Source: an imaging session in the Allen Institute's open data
# The neurons that take over when the picture stops

When a steady train of moving stripes paused for one second, the visual cortex of this running mouse did not fall quiet. About one neuron in five turned down, one in eight turned up, and the average hardly moved. The rising neurons look at first like detectors of a missing stimulus. But most began to rise before anything was missing, and a quarter of them also answered to stripes that simply stood still. They behave like cells that the moving pattern holds down and a pause lets go.

Two things about them were less expected. They were commonest at the same depth in two different visual areas. And they rose more strongly within a steady rhythm than in a later irregular block, although rhythm was not the only difference between the two.

## The circuit and the experiment

Primary visual cortex (V1) receives the eye's signals through the thalamus and passes them to higher areas, among them the neighbouring lateromedial area (LM). In both, input arrives mainly in layer 4, is reworked in layers 2 and 3, and leaves for distant targets largely from layer 5. Inhibitory neurons act at every stage, so a stimulus can silence a cell as well as drive it. One theory holds that this circuit predicts its input and signals the errors. A plainer one holds that its activity reflects only what is on the screen and what was there a moment ago.

This session from the Allen Institute's OpenScope project tests those ideas with timing. A five-month-old female mouse carried the calcium indicator jGCaMP8s in the cell bodies of excitatory and inhibitory neurons alike. For 73 minutes, 1,999 neurons were imaged about 11 times a second, in V1 and LM, at nominal depths near 60, 200, 320 and 393 µm. Activity is given as the percentage change in fluorescence (ΔF/F). Responses began within about 0.1 s of the recorded stimulus times. The mouse had no task and ran for 85% of the session, at a typical 30 cm/s.

In the 27-minute main block, one drifting grating appeared 2,239 times, for 0.37 s each, with 0.33 s of grey between. Occasionally the grey gap was a little shorter or longer, and 67 times a delayed or omitted grating stretched it to about one second. Before and after this block, gratings in 14 directions came at the same rhythm, mixed with blanks and stationary gratings. Later came a rapid stream of gratings, a block of the original grating at irregular intervals, a continuous grating of varying speed, a noise movie and small grating patches. All measurements below come from this one session.

## A pause changes which cells are active

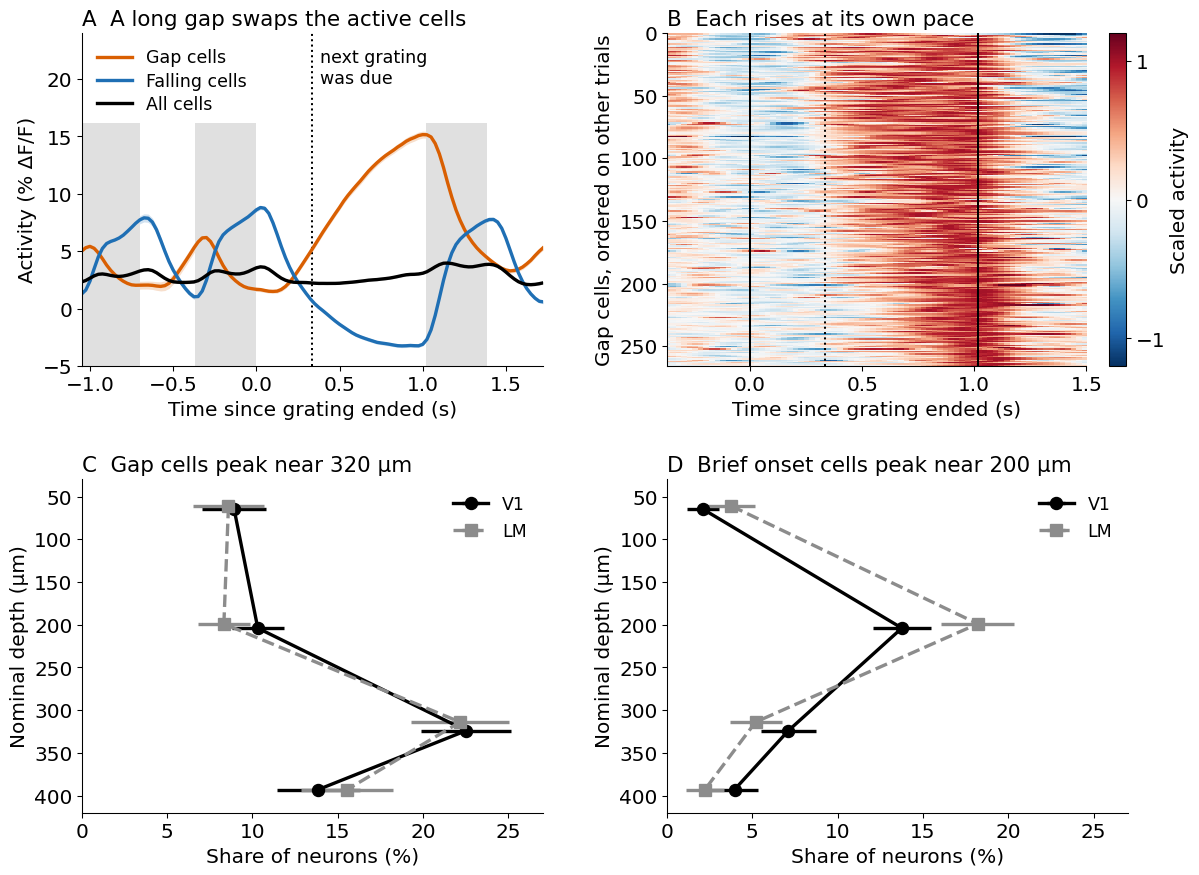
*Figure 1. A: activity around one-second gaps; shading marks gratings. B: individual gap cells, with solid lines bounding the gap. C, D: two kinds of response by depth, with standard errors.*

Late in a long gap, 266 neurons (13%) were reliably more active than during the ordinary rhythm. I call them gap cells. They gained 10% ΔF/F on average, while 365 other neurons (18%) lost 8%. Across all cells the change was −0.2 ± 0.1%. The balance holds for fluorescence; inferred bursts of firing, a measure that probably misses steady low rates, rose by about a third. By neither measure was grey a time of rest.

The exchange was dependable. Each cell's change repeated across separate halves of the gaps (correlation 0.93). In 63 of the 67 gaps, gap cells chosen on other trials exceeded the level reached in 99% of ordinary cycles.

Behaviour does not account for it. Running speed changed by 0.2 ± 1.5 cm/s during the gaps and pupil area by about 1%. The rise was similar with and without rapid eye movements. In the irregular block it was 6.6% during running and 5.7% in 15 gaps at rest, whereas stopping cut tuned responses to gratings by about 40%. The signal also belonged to the cell bodies, since the tissue around them brightened only about one-sixteenth as much.

The probable mechanism is release from inhibition. Gratings excite one set of neurons, which recruit inhibition onto another, and the second set recovers when the first winds down. Calcium imaging cannot show that inhibition directly.

## The rise is timed from the last grating

As a group, gap cells turned upward about 0.2 s after every grating ended, in ordinary cycles too, and 60% were detectably rising before the next grating was due. Normally that grating cut them off, and a long gap simply let them continue. Individual cells reached half their peak fluorescence between 0.28 and 0.72 s (the middle 80% of cells), and each tended to keep its own pace across trials (correlation 0.60). Surface cells were the slowest, with a median of 0.65 s. The calcium signal, which builds and fades over about 0.3 s, stretches these ramps. The group's inferred firing was halfway up by 0.3 s and had done most of its rising by 0.5 s.

The rhythm did not set this pace. The median half-rise time of the fluorescence was 0.50 s in the steady block and 0.48 s in the irregular one. Nor did the rise need long training within the session. It was present in the opening block, and at full size in the first long gap of the main block.

Other neurons showed little sign of keeping the beat. A group of 168 cells gave a brief response of 7.5% at each grating's onset. When the grating failed to come, they gave −0.05 ± 0.16%, with no echo of the expected event. A grating that came 0.2 s early raised activity above the usual level in only 8 of 1,999 neurons and lowered it in 18. One that came 0.15 s late changed no single cell detectably, although about 35 trials of each could miss small effects.

This agrees with Huang and colleagues (Science Advances, 2026), who found ramps between stimuli even in naive mice and attributed them to recovery from the preceding stimulus. The spread of rise times here may reflect cells that sit at different distances below threshold as inhibition fades, as well as differences in how they clear calcium.

## Both areas put gap cells at the same depth

Gap cells made up 13% of neurons in V1 and 13% in LM, so the higher area had no extra share. Depth mattered far more. From top to bottom, the shares were 9%, 10%, 23% and 14% in V1, and 9%, 8%, 22% and 16% in LM. The peak near 320 µm largely remained among cells with similar recording noise.

That level was not specialised for absence, however. Falling cells were just as common there, at 25%, so it was simply the level where a pause changed the most cells. The lopsided level lay near 200 µm. There gap cells were only 27% of the neurons that changed, against 47–60% at the other depths, and average activity fell by 1% ΔF/F in a gap.

The brief onset cells also had their home near 200 µm. They formed 16% of neurons there and only 3–6% at the other depths, with the same peak in both areas. Cells that peaked just after the grating vanished were, like gap cells, commonest near 320 µm, at 16% against 4–6% elsewhere. The upper of these two levels thus emphasised the arrival of a stimulus, while the lower gave about equal weight to its presence and its absence.

The layers are uncertain. The 200 µm planes held small, tightly packed cell bodies, 13–14 µm across, and the 320 µm planes held fewer and larger ones, 15–16 µm across. My guess is that the nominal depths are too shallow and that these planes lie near layer 4 and upper layer 5. If so, the onset cells would reflect freshly arriving input, from the thalamus in V1 and largely from V1 in LM. The gap cells would be largely deep neurons that fire on their own whenever inhibition allows.

## Some gap cells want a blank, others want stillness

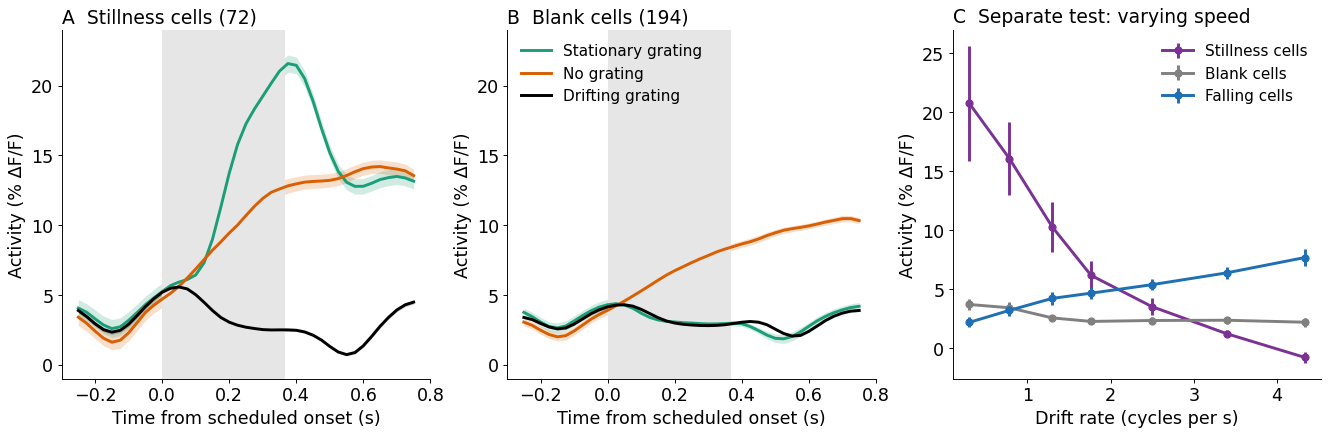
*Figure 2. A, B: gap cells divided by their response to a stationary grating; shading marks the scheduled stimulus. C: the same groups tested later with a continuous grating of changing speed.*

A grey screen lacks both contrast and motion, and the stationary gratings separate the two. For 194 gap cells, taken together, a stationary grating was as suppressive as a drifting one. These blank cells apparently need this pattern to go away. The other 72 were clearly more active for stationary than for drifting stripes, and as a group they responded to stationary stripes even more than to grey. Such stillness cells made up 27% of gap cells, against 8% of other neurons. The two groups may be ends of a continuum.

The distinction predicted what the cells did in other blocks. When a stationary grating interrupted the rapid stream, 92% of stillness cells increased their activity, against about half of blank cells. When the continuous grating changed speed, independently of the mouse's running, stillness cells fell smoothly from 21% near standstill to −1% above four cycles per second. The correlation with speed was −0.58, whereas time-shifted comparisons never exceeded 0.23 in size. The blank cells as a group went only from about 4% to 2%, a trend within the range of chance. Eight abrupt halts of this grating raised stillness cells by 13% and blank cells by 0.2%.

The same neuron could therefore pass for an omission detector in one experiment and a detector of halted visual flow in another, when a dislike of fast motion could explain both. Muzzu and Saleem (Cell Reports, 2021) showed that V1 neurons responding to sudden halts tend to prefer slow speeds. This session links that preference to part of the response to temporal gaps.

The blank cells resemble neurons known to be suppressed by contrast. These include inhibitory VIP neurons, which high-contrast gratings suppress (Millman and colleagues, eLife, 2020), but the label here cannot tell cell types apart. Nor did every pattern hold gap cells down. About one in five, in both groups, was driven more strongly by its best drifting direction than by grey. And 76% responded repeatably to the noise movie, as did 75% of all neurons.

## The rise was larger under a steady rhythm

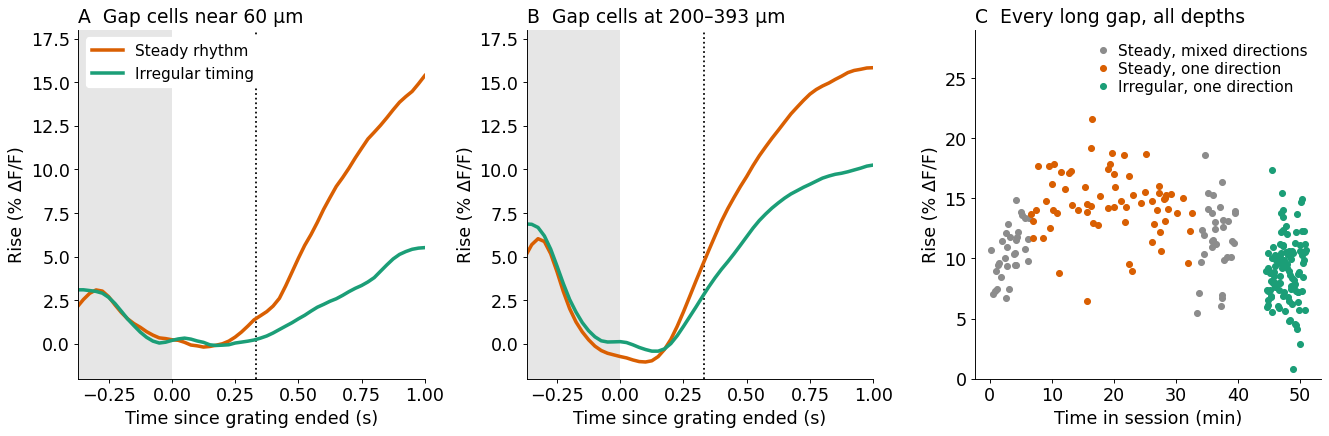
*Figure 3. A, B: gaps of at least one second in the two timing contexts. Cells were chosen equally from both contexts and measured on other trials. The dotted line marks when the steady rhythm's next grating was due. C: the rise in every long gap.*

Simple recovery predicts that one second of grey after the same grating should always have the same effect. It did not. From their trough, gap cells rose by 15.1% in the steady block and by 9.3% in the irregular block, a ratio of 1.6 (95% interval about 1.35 to 1.9). Even cells chosen for their activity in the irregular block alone rose 1.3 times more in the steady one. Of 395 neurons that rose in either setting, 68 clearly favoured the steady block and 18 the irregular one.

The ratio was about 1.5 to 1.7 at the three lower depths and 2.9 near the surface, with similar surface values in V1 and LM. The surface estimate rests on only about 13 cells, and its interval runs from 1.6 to 5.2.

Part of the difference is probably optical, because the focus drifted by about 10 µm over the session. Cells that dimmed between the blocks lost the most, and among 64 cells of stable resting brightness the ratio was 1.4 (1.1 to 1.8). Other dull explanations fail. Matching running speeds left the ratio unchanged, and average pupil area differed by only 3%. Grating-driven cells answered the grating that ended a one-second gap equally in both blocks (11.3% and 11.2%). The immediately preceding interval was not responsible either. Irregular-block gaps that followed an ordinary interval still gave only 8.7%.

Yet the extra activity is not simply a reaction to a broken prediction. It was already present when the next grating fell due. By then gap cells had risen 5.0% in ordinary steady cycles, in which nothing went wrong, against 2.8% in the irregular block. Anticipation could do this, but so could a general increase in these cells' gain, which the long gap then exposes.

Rhythm need not be the cause. With steady timing but mixed directions, the rise was intermediate, at 11–13%, although the surface cells kept their full response. The screen was grey for 69% of the irregular block and 49% of the steady one, so slow adaptation could contribute. The irregular block also came only once, after the rapid stream, so an after-effect is possible, although the rise showed no steady recovery over its six minutes.

Huang and colleagues alternated fixed and irregular blocks of the same mean interval, using longer gaps and imaging layers 2 and 3 of other cortical areas, and found nearly identical responses. Knudstrup and colleagues (bioRxiv preprint, 2024) did find increased activity at omitted stimuli in superficial V1, in mice trained on a sequence over days. My guess is that deep gap cells mostly report release from suppression, while a few superficial ones are also sensitive to how rare a pause is. Alternating the two contexts with equal amounts of grey would test this.

## Preferences hold through half an hour of repetition

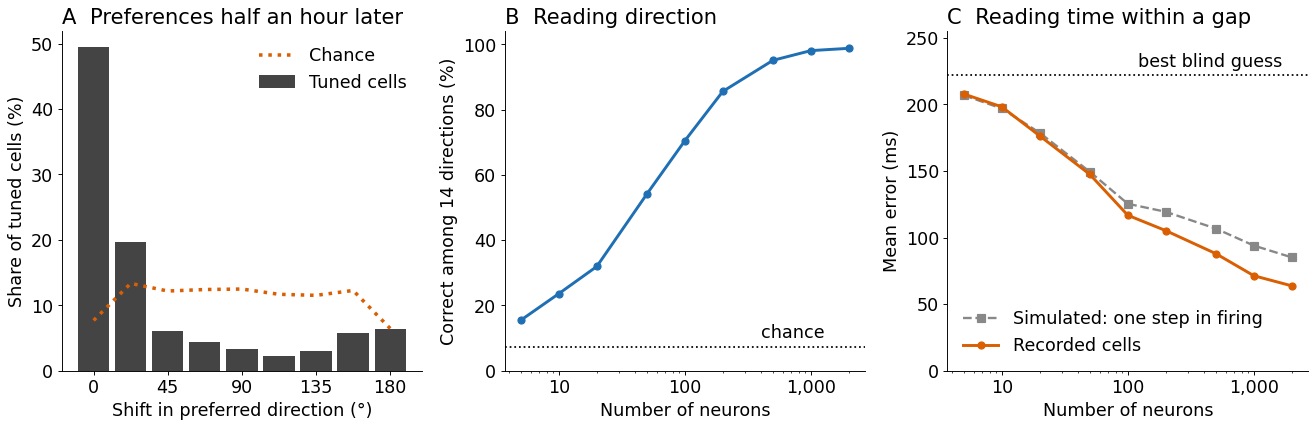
*Figure 4. A: how far each tuned cell's preferred direction moved across the main block. B, C: readout from random sets of neurons, tested on separate trials. The simulated cells in C switch to a new steady firing rate when the grating ends, and have realistic calcium decay and noise.*

Most neurons kept their preferences. Of 1,088 cells tuned to direction in the opening block, 71% preferred a direction within 22.5° of the original about half an hour later, against 20% by chance. The repeated grating did not wear out its cells either. Their response was 6.7% early in the main block and 8.4% in its last five minutes.

Below the surface planes, the share of tuned neurons during running stayed at 55–56%, and the median response of strongly tuned cells changed only 1.07-fold. Those preferring the repeated direction or its neighbour gained 1.3-fold while the rest stayed level, which may be a modest strengthening by repetition.

Near the surface the tuned share grew from 18% to 27% and responses doubled, but mostly, it seems, because cells drifted into focus. Their resting brightness above the surrounding tissue also nearly doubled. Surface cells that did not brighten hardly changed, with responses 1.06 times as large and a tuned share of 27% before and 28% after.

## A few hundred scattered cells carry direction and elapsed time

A readout trained on the opening block identified which of 14 directions was shown half an hour later on 31% of trials with 20 random neurons, 71% with 100 and 96% with 500. One hundred cells near 320 µm gave 79% in each area, whereas 100 surface cells gave 39–47%. Running was also widely represented: 100 neurons explained 53% of the variance in speed, and all of them explained 83%, although movement of the brain may contribute.

The population's fluorescence also tells how long the screen has been grey. Within the first second, 100 neurons gave the elapsed time with a mean error of about 120 ms and all neurons with an error of about 60 ms, against 222 ms for the best blind guess. The 266 gap cells alone did about as well as the whole population, and the irregular block supported almost the same precision.

Much of this clock lies in the slowness of the calcium signal. Simulated cells that merely stepped to a new firing rate did nearly as well in sets of 100, and reached 85 ms all together. Only the remaining advantage points to neurons whose firing changes at different rates. The clock also travelled poorly. A readout trained on the steady block mistook 0.95 s for about 0.5 s in the irregular one, probably through both the weaker rise and the drifting focus.

These signals had almost no local map. The similarity of two neurons' direction tuning, as a correlation, was 0.16 within 20 µm, 0.06 at 20–40 µm and 0.04 beyond 80 µm, about the same as between V1 and LM. Shared light may inflate the closest value. Gap cells were likewise scattered among the grating-driven cells. That intermingling would let the same local inhibitory neurons reach both groups, which is the simplest way to build a circuit in which one group takes over as soon as the other stops.

